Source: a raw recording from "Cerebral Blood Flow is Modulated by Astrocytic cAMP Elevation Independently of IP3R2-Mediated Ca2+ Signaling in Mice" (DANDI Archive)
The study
The authors ask whether raising cAMP in mouse cortical astrocytes changes vessel diameter, and whether that needs calcium release through IP3R2. Astrocytes express bPAC, a bacterial enzyme that makes cAMP under blue light, delivered by AAV.

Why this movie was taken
It is one of a set of recordings of astrocyte calcium around blue-light pulses of different lengths (200 ms, 1 s or 3 s) in bPAC and control mice; it was not chosen for its content. A male bPAC mouse, about 10 weeks old, under ketamine-xylazine, is imaged over somatosensory cortex with a one-photon macroscope. Left: fluorescence of a red astrocytic calcium indicator, brighter when calcium rises; vessels are dark and single cells are not resolved. Right: smoothed brightness change from the first 14 s (mid-grey none, white brighter, black dimmer; ±39.4%). Blue light is on from 14.2 to 17.2 s; the even flash then is light leaking into the camera. The clip runs 0 to 89.4 s, 0.6 s per frame (three 5 Hz frames averaged), an excerpt of a longer recording. Blood volume, movement and bleaching also alter brightness; neither motion nor bleaching was corrected. Spatial scale is not recorded; the view may be rotated or mirrored.

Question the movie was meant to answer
Does the astrocyte calcium signal change after the blue-light pulse and, if so, when, where and in which direction?

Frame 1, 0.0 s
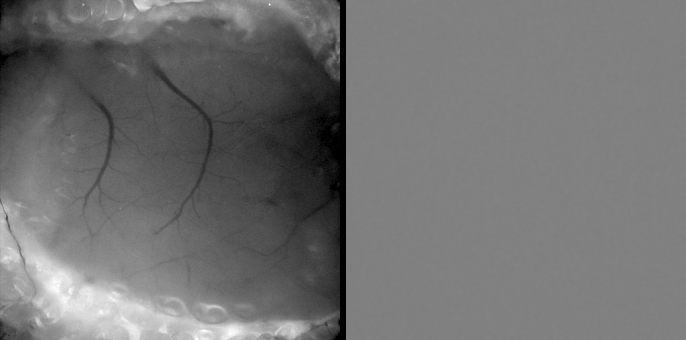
Astrocytes in the mouse somatosensory cortex tile the tissue and wrap its vessels with endfeet, which places them between neurons and blood supply. Their indicator reports cytosolic calcium, pooled here over many unresolved cells and their fine processes. Pial vessels cross the surface as two tapering trunks with fine side branches, dark because they lack indicator and haemoglobin absorbs light; whether they are arterioles or venules cannot be told from this frame. The brightest margins are probably bone or the window's edge, so they should not be read as calcium-rich cortex.

In astrocytes generally, Gq-coupled receptors, including those for noradrenaline, produce IP3, which releases calcium from the endoplasmic reticulum mainly through IP3R2. Blue light will bypass receptors and make bPAC convert ATP to cAMP inside these cells. The cAMP could engage PKA or Epac and perhaps promote store release, but whether calcium follows is the question.

For now the astrocytes are at rest, with no blue light yet: the change map is almost evenly mid-grey, so no region departs from its early average. Ketamine-xylazine anaesthesia is known to suppress spontaneous astrocyte calcium activity, which would favour such a quiet baseline, though local events in single cells could go unseen.

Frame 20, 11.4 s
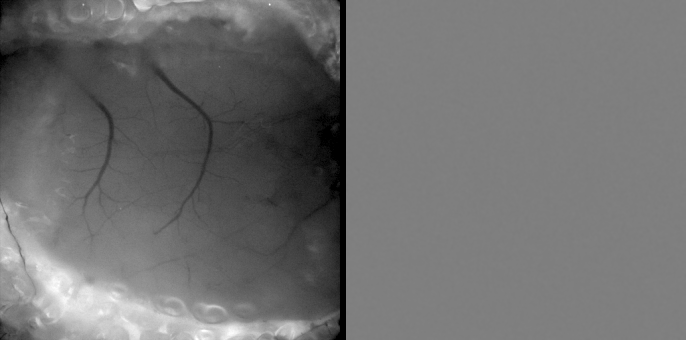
The astrocytes stay at rest through these 11 s, with their pooled calcium signal near its early average: the change map remains an even mid-grey across the cortex, with no wave, patch or perivascular rise. The two vessel trunks also keep their course and show no obvious change in calibre. A population-wide surge, such as the noradrenaline-driven ones seen in awake mice at arousal, is therefore absent, as expected under ketamine-xylazine. Because the map spans ±39.4%, shifts of a few percent or activity in single cells could still be hidden.

Bleaching has not visibly dimmed the map either, so a large change after the pulse would be hard to blame on drift already under way. The flat map cannot tell us whether resting cAMP or calcium is high or low, since any constant level, including one set by bPAC's dark activity, is absorbed into the baseline.

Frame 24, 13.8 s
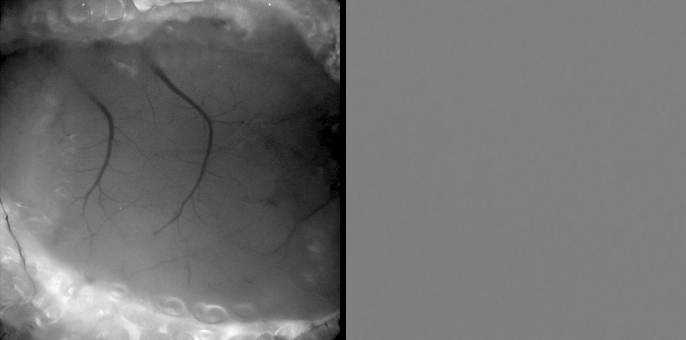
The astrocytes enter the light pulse still at rest: up to this last frame before blue light, the change map stays evenly mid-grey over tissue and vessels alike, with nothing beyond frame-to-frame flicker. No large spontaneous calcium event was therefore building across the population, so a strong rise or fall soon after 14.2 s could not be put down to one already under way.

The timing of any response should be informative. bPAC's flavin-binding BLUF domain switches on quickly in blue light, and in other preparations its activity decays over seconds to tens of seconds after light off, so cAMP should build up during the pulse and could outlast it. Calcium coupled through PKA, Epac or store release would probably lag behind. During the 3 s pulse itself, leaked light will hide the indicator, so the earliest part of a response may be missed.

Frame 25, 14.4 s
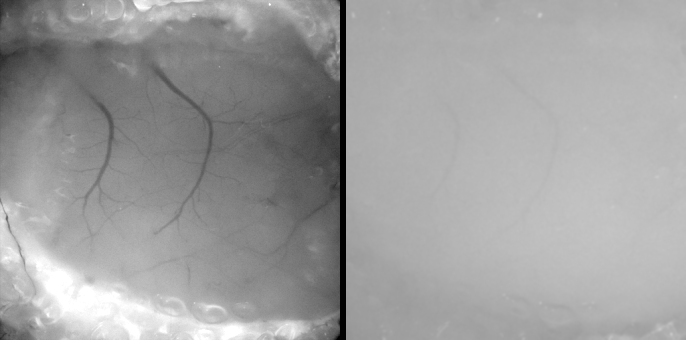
Blue light has now reached the cortex, so bPAC in the astrocytes should be starting to convert ATP to cAMP, but the frame reports neither cAMP nor, reliably, calcium. Brightness jumps between consecutive frames across the whole field, by 15-20% over cortex, including the bony or window margins where no cortical astrocytes lie. That simultaneous onset with no origin or spread is the expected light leak, not a calcium wave; the margins gain a smaller percentage largely because they are brighter to begin with.

The vessel trunks gain proportionally less than the tissue around them. Haemoglobin absorbs blue light strongly, so blood probably removes part of the stimulating light or of the glow it excites; this should not be read as low calcium in perivascular endfeet. Vessel calibre shows no obvious change, which is unsurprising less than a second into the pulse, since cAMP must still accumulate and act on downstream targets. A fast calcium rise beneath the flash cannot be excluded, and brightness free of leak returns only after 17.2 s.

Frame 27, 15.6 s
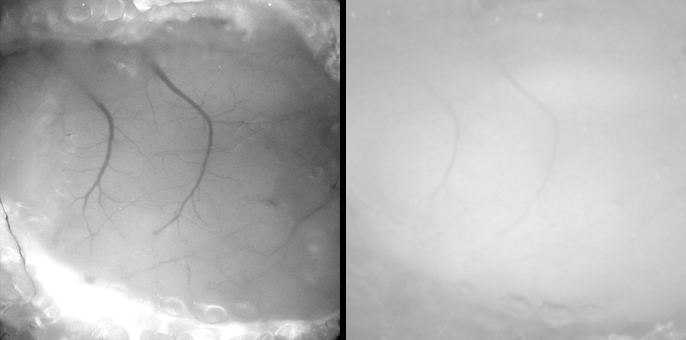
The astrocytes now probably raise their calcium together, about a second into the pulse. Brightness steps up by about 18% at light-on, gains only 2-3% more over central cortex by 15.0 s (under 1% at the margins), then climbs steeply by 15.6 s, by a further tenth of baseline. An even light leak should not do this: the second rise is strong across cortical tissue, including a patch beside the larger trunk's upper part, but weaker at the bony or window margins and along the vessels, where blood lacks indicator. The astrocyte response can therefore already be read during the pulse.

With no obvious spreading front, many cells probably respond in parallel to their own bPAC rather than relaying a wave. The delay fits cAMP building up before calcium is released, though IP3R2 involvement is untested here. Blue light can directly brighten some red indicators [PMC3586699], but a control mouse of this set given 1 s of light shows only the flash, with no second rise. Vessel calibre has not obviously changed.

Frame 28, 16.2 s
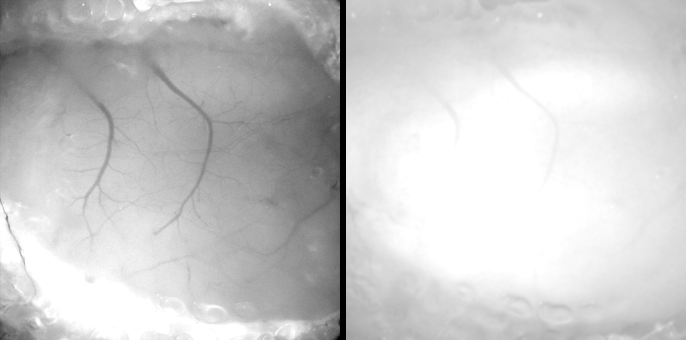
The astrocytes' calcium rise probably continues steeply and across the population, under blue light that has not changed since 14.2 s. Most of the central cortex around the two trunks, plus the patch beside the larger trunk's upper part, now reaches the map's +39.4% ceiling, and the tissue also brightens in the raw view. The bony or window margins gain much less, perhaps from scattered tissue fluorescence, which supports an indicator response on top of the leak.

The gradient toward the edges could reflect uneven bPAC or indicator expression, or weaker light there. The white area's edge marks where tissue crosses the ceiling, so its growth is not evidence of a travelling wave, and peak size is hidden. The smaller trunk's lower part fades from the map through this same saturation; in the raw view both trunks keep their calibre, so visible constriction does not explain the gain. Accumulating cAMP may be promoting store release, perhaps reinforced by calcium's own action on IP3 receptors, but neither is measured.

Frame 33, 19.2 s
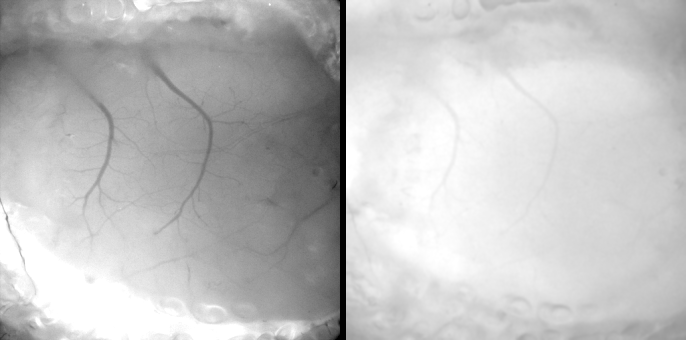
The astrocytes' calcium stays high after blue light ends, so leaked light cannot explain the response. Their signal climbs further at 16.8 s, late in the pulse, then steps down at 17.4 s because the leak stops. With the leak gone, cortex holds a plateau at 17.4-18.6 s, about 40% above baseline around the smaller trunk and 28% beyond the larger one, before slipping to 37% and 26% by 19.2 s. The calcium peak therefore lies close to or just after light off, not at the apparent maximum within the flash.

The strongest response surrounds the smaller trunk and the tissue beyond it. Both sides hold and begin to decline nearly together; the shrinking white area marks the stronger side falling below the map's ceiling, not a retreating wave. Pumps returning calcium to the endoplasmic reticulum or out of the cell are probably starting to outpace release, while residual cAMP may sustain it.

Slow light-activation of the indicator is an unlikely alternative: a control mouse given 1 s of light is back at baseline within a second of light off, whereas this mouse, given 1 s in another recording, brightens mostly after its light has ended. Neither trunk narrows by more than about 1%, so blood loss from them is not the cause.

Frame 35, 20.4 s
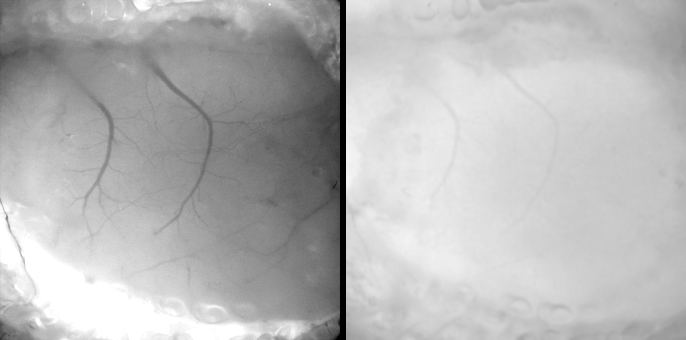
The astrocytes are now clearing calcium across the whole cortical field. Within 1.2 s their signal falls from roughly a third above baseline to about 27%, dropping at both steps and faster than in the preceding second, and no tissue now stays at the map's ceiling. The tissue beyond the larger trunk falls to 22-23%, while the side around the smaller trunk, near 32%, remains highest. A decline this nearly simultaneous, with no retreating front, suggests that each cell restores its own balance: SERCA and plasma-membrane pumps probably outpace release as bPAC shuts off, phosphodiesterases break down cAMP, or IP3 receptors inactivate.

Bleaching is unlikely to explain so fast a fall, because the signal was almost flat before the pulse. Neither trunk visibly widens, so there is no sign that a large rise in blood volume is dimming the tissue, although changes in unresolved vessels could contribute.

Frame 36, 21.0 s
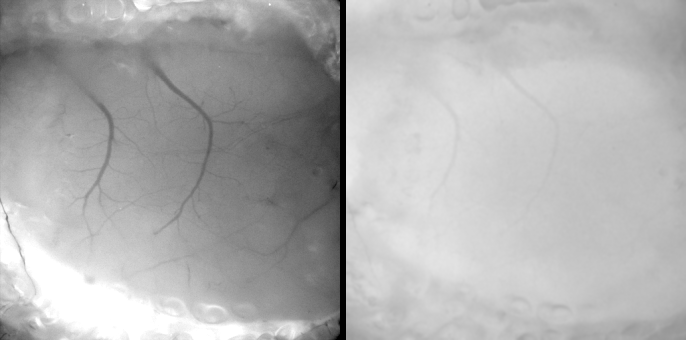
The astrocytes go on clearing calcium: in 0.6 s their pooled signal drops by another 3-4% of baseline, to roughly a quarter above it, the fastest step of the decline so far. Tissue beyond the larger trunk is now lowest within the cortical field, at about 20%, while that around the smaller trunk stays higher, near 28%, yet all of it dims together.

The whole cortex held a plateau for more than a second after light off before this fall gathered speed. That fits poorly with a light-activated indicator relaxing once the light stops, and better with release shutting down while pumps keep working. In neurons, bPAC-evoked cAMP currents took about 10 s to halve [PMC8522238], so the brake here could lie downstream of cAMP, perhaps in IP3 receptor inactivation or partly emptied stores; neither is measured. The margins dim too, so a shared optical or blood-volume contribution remains possible, although neither trunk visibly widens.

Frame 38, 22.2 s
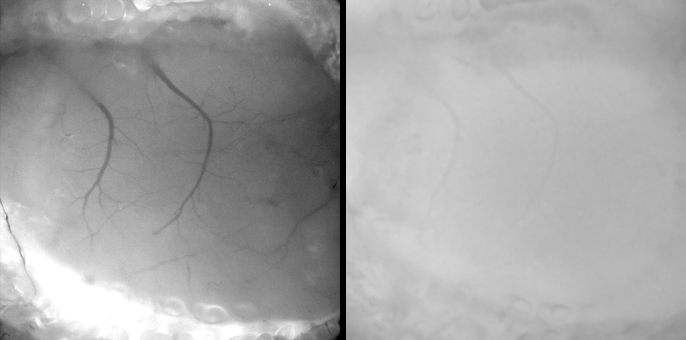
The astrocytes keep clearing calcium: their pooled signal falls at both steps, from roughly a quarter to about a fifth above baseline across cortex. Cells on both sides of the trunks dim together with no retreating front, as expected if each one pumps calcium back into its stores or out across its membrane. Tissue beyond the larger trunk is lowest, while that around the smaller trunk and near the cortical edge stays higher. Cells in the central region, between the trunks, have lost the largest share of their peak, so they may shut off release sooner or clear calcium faster, but local blood volume could deepen this dip.

The trunks stand out less on the map because tissue falls toward their smaller gain; their calibre does not visibly change. Central cortex now exceeds the bony or window margins little, and tissue beyond the larger trunk not at all, so much of the calcium-specific excess there has probably gone. The margins peaked and are falling a little later than central cortex. Some remaining elevation may be fluorescence scattered from elsewhere rather than local calcium, so this fifth should not be converted directly into a calcium level.

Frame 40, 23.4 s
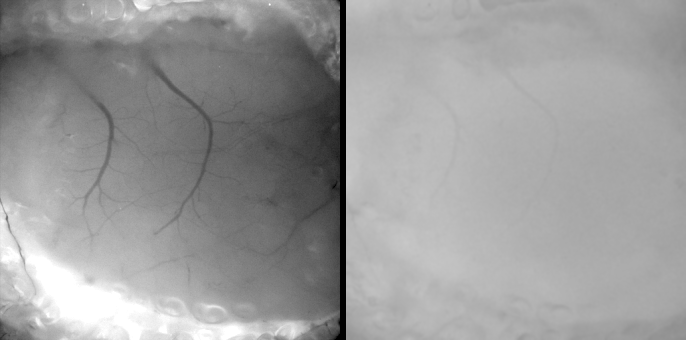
The astrocytes go on lowering their calcium, about six seconds after light off: their pooled signal falls at both steps, from about a fifth to roughly 15% above baseline. The absolute loss, about 4% of baseline in 1.2 s, is already below the 6% lost at the steepest point near 21 s, but the fraction cleared is unchanged, about a fifth of what remained. A constant fraction is what pumps working well below saturation would give, with calcium removal proportional to the excess still present. Pumping therefore probably still exceeds any release that residual cAMP sustains, although bPAC may not yet be fully off.

Tissue beyond the larger trunk remains the lowest part of the cortex, near 12%, and cells around the smaller trunk the highest, near 18%, but both fall together, so this is still a parallel recovery rather than a retreating wave. The central cortex is now about level with the margins, which are dimming as well. Their shared decline means that scattered fluorescence or blood volume could contribute to what remains. Neither trunk visibly changes calibre, so any dilation or constriction following the calcium rise is either absent, too small to see here or still to come.

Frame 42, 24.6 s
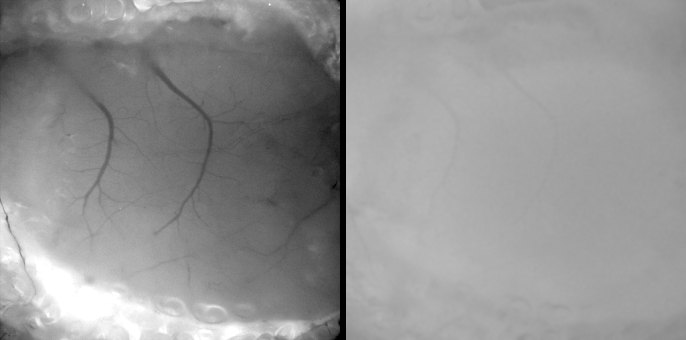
The astrocytes continue to bring their calcium down, about seven seconds after light off. Their pooled signal falls at both steps, from roughly 15% to about 12% above baseline. This loss of about 3% is again smaller than in the previous 1.2 s, yet still close to a fifth of the remaining excess. The slowing is therefore what calcium pumps would show as their substrate falls, and it needs no renewed release, although residual cAMP could sustain a little.

Cells around the smaller trunk and toward the lower cortical edge remain highest, and those beyond the larger trunk lowest, so the response pattern fades in place rather than spreading or retreating. The margins dim as well, leaving a shared optical or blood-volume contribution possible. The trunks stand out still less on the map, without visible change in calibre, because the surrounding tissue is nearing their small gain. The signal has not yet reached baseline, so whether it settles there or undershoots is still open.

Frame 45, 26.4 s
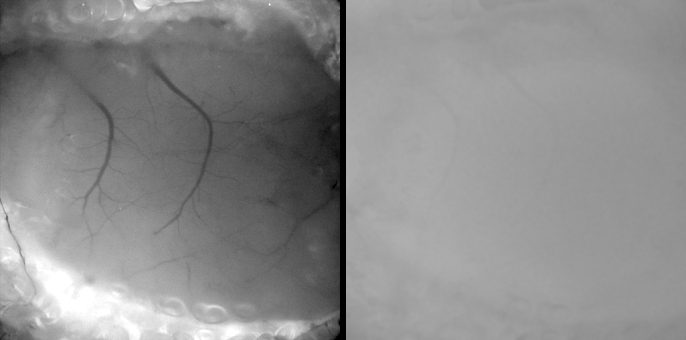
The astrocytes are still lowering their calcium, about nine seconds after light off, but recovery is now slowing in relative terms too. Their pooled signal falls by only a few percent of baseline in 1.8 s, from about 12% above it to just under a tenth in central cortex, and the share of the remaining excess cleared each 1.2 s drops from about a fifth to about a seventh. A single pump-driven decay would keep that share constant, so something now holds the signal up: perhaps residual cAMP supporting a little release, or slower clearance in some cells or compartments. A light-activated part of the indicator signal is an unlikely source, since a control mouse given 1 s of light showed no such tail.

Cells around the smaller trunk and toward the lower cortical edge remain highest, so the pattern still fades in place. Both trunks stay faintly darker than surrounding tissue on the map, which suggests that some remaining excess comes from the tissue indicator rather than a shared optical offset. Their calibre does not visibly change, so this large response has not yet been followed by an obvious change in these surface vessels.

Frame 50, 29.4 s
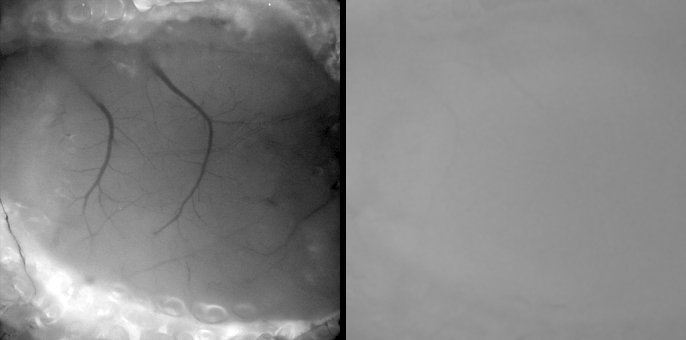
The astrocytes are now in the slow tail of their recovery, about 12 seconds after light off: over 3 s their pooled signal slips only a few percent, from just under a tenth to roughly 7% above baseline in central cortex. They lost more than that in single 1.2 s intervals earlier, so the slowing is now clear. Calcium near its resting level gives the pumps little to move, and residual cAMP could still sustain a trickle of release, though neither is measured.

Cells beyond the larger trunk are closest to baseline, about 4% above it, while those around the smaller trunk remain highest, at 9-10%. The trunks have nearly vanished from the map without visible change in calibre, so the tissue-specific excess is almost gone. The margins keep a similar small elevation of 5-7%, so much of this remainder could be a shared optical or blood-volume contribution. No undershoot has appeared.

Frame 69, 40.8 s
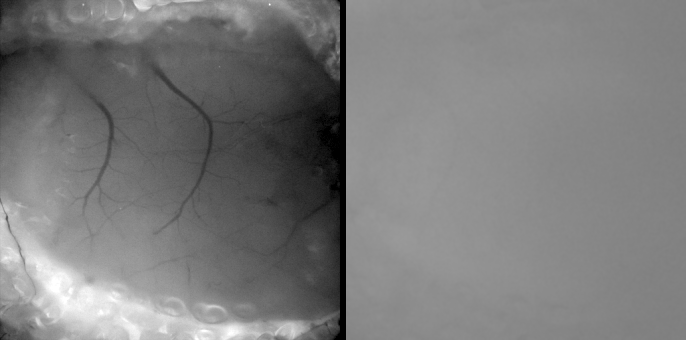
The astrocytes have almost completed their recovery, and their remaining change is very slow: over 11 s the pooled signal slips gradually by only 2-3% of baseline, to roughly 4-5% above it in central cortex. Beyond the larger trunk it is within about 2% of baseline, and around the smaller trunk still 6-7% above it. No second rise, wave or undershoot appears, so nearly 24 s after light off the pulse has produced one transient rather than visible repeated population-wide release. Any cAMP that remains is evidently not enough to re-trigger it, perhaps because bPAC has shut off and phosphodiesterases have cleared most of it, or because stores or IP3 receptors have not recovered.

The trunks are now barely distinguishable from tissue on the map, and the margins keep a similar small gain, so this smooth residue need not be calcium. The slip, about 2% per 10 s, is much faster than the drift of 0.3% per 10 s before the pulse, so bleaching at that rate explains little of it; a slow calcium tail or blood-volume drift could shape the rest. Neither trunk visibly changes calibre, although small diameter changes would be missed at this scale.

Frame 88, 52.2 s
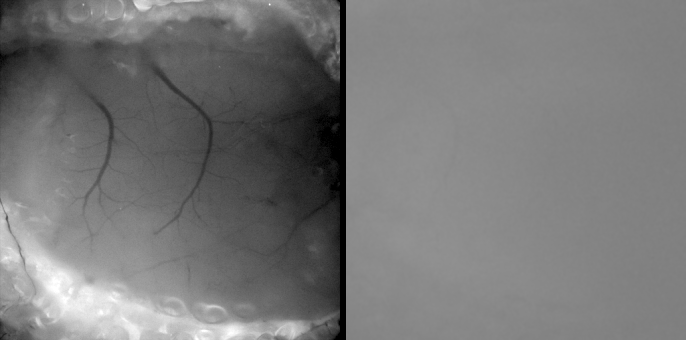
The astrocytes drift slowly toward rest: over these 11 s their pooled signal slips by another 1-2% of baseline, to roughly 4-5% above it around the smaller trunk and within about 1% beyond the larger one. No second rise, wave or undershoot appears 35 s after light off, which strengthens the reading of a single transient. Stores have probably been refilling and cAMP falling, but neither is measured. The drift is shared by the margins, so part of it may be optical or vascular, but it remains several times faster than the pre-pulse drift, too fast for steady bleaching alone.

A faint dark line still follows the smaller trunk on the map. It is not new: the trunk brightened less than the tissue during the response, and the difference, about 0.6% of baseline, has held nearly steady since about 32 s. The line is therefore a remnant of the tissue's own excess signal. The trunk's calibre stays within about 1% of its starting width and the image does not shift measurably, so this is not evidence of dilation.

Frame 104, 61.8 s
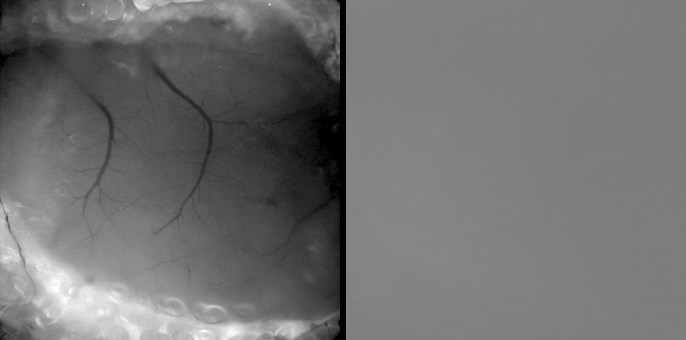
The astrocytes are now back at about their pre-pulse level, 45 s after light off. Their pooled signal slips by another 2-3% of baseline, leaving around 1% above it near the smaller trunk and almost none between the trunks, while tissue beyond the larger trunk is already about 1% below. No second rise or wave follows, so any remaining cAMP is not visibly driving further population-wide release.

This drift is smooth, shared with the margins, and faster than over the previous 11 s, about 2.5% per 10 s. A calcium recovery should flatten as it nears rest, and steady bleaching should not speed up, so a slow dimming such as more blood in unresolved vessels, or a real further fall in astrocyte calcium, probably contributes. The return to mid-grey need not mark exactly resting calcium.

The faint dark line along the smaller trunk has weakened to about half its earlier strength by 61.8 s, while both trunks keep their calibre. That fits the tissue's last excess fading around it, rather than a sustained dilation, although diameter changes of a percent or so would be missed.

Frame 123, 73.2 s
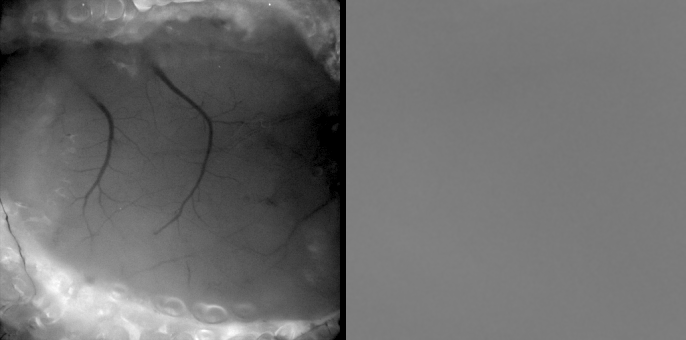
The astrocytes show no second response 56 s after light off, but their pooled signal keeps slipping, by roughly another 1-2% of baseline, and is now below its pre-pulse level across cortex. The dip is about 2-3% in the patch around the larger trunk's upper part, close to 2% beyond that trunk and about 1% around the smaller one. It began beyond the larger trunk before 62 s and extended to the rest of the cortex by about 69 s, with no travelling front, and the margins drift down too.

A true calcium undershoot is possible, for instance if pumps stay active or stores are still refilling. Bleaching contributes, but the pre-pulse drift of about 0.3% per 10 s is several times slower than the 1.3% per 10 s seen now, and a control mouse's signal slid slowly too, at only 0.2% per 10 s over this interval. A slow rise in blood volume could also dim the tissue by absorption, but neither trunk widens measurably, and the faint line along the smaller one has almost gone.

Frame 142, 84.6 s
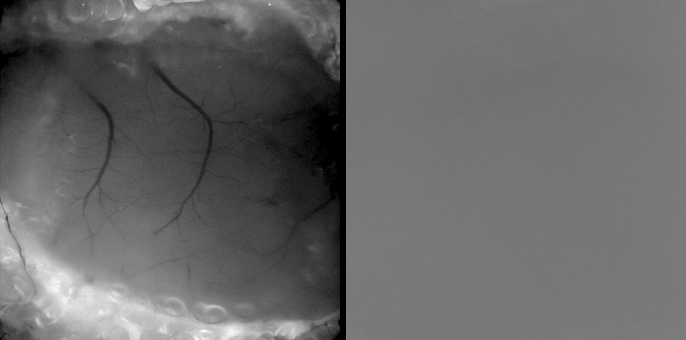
The astrocytes remain quiet 67 s after light off, with no second rise, wave or local burst, so the pulse has still produced only one visible population-wide transient. Their pooled signal slips by another 1-2% of baseline, to about 4% below it around the larger trunk's upper part. Around the smaller trunk it is now about 3% below, much like tissue beyond the larger one, so the earlier difference between the two sides has gone.

The decline is gradual, broadly shared with the margins, at 2-3.5% below, and shows no clear sign of levelling off. Bleaching at the pre-pulse rate would account for about 2% by now, so it may explain much of the deficit, but not the present pace of about 1.6% per 10 s. Somewhat lower astrocyte calcium, more blood in unresolved vessels or a small focus shift could supply the rest, which this signal cannot separate. Neither trunk changes calibre measurably, so there is still no sign of a large, delayed response in these surface vessels.

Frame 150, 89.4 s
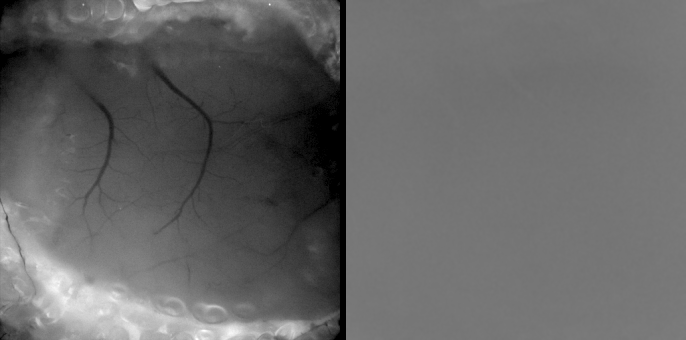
The astrocytes end the clip quiet, 72 s after light off, with no second rise, wave or local burst. Their pooled signal slips by about 0.5% in these last 5 s, to 3-4% below baseline across cortex and nearly 5% below around the larger trunk's upper part. Bleaching at the pre-pulse rate would give about 2%, close to what a control mouse shows by this time, so roughly half of the deficit may be bleaching; the rest could be a small calcium undershoot or more blood in unresolved vessels. A faint light line along the trunks in the last seconds fits tissue having dimmed slightly more than the vessels, and neither trunk changes calibre measurably.

Overall, the movie shows one broad, near-simultaneous rise that began about a second into the pulse, outlasted it and mostly decayed within about 12 s. Astrocyte calcium release driven by bPAC's cAMP is the best-supported cause: a control mouse given 1 s of light showed only the flash, and in bPAC mice given shorter pulses the signal rose mainly after light off. Only IP3R2 loss would test the release route.

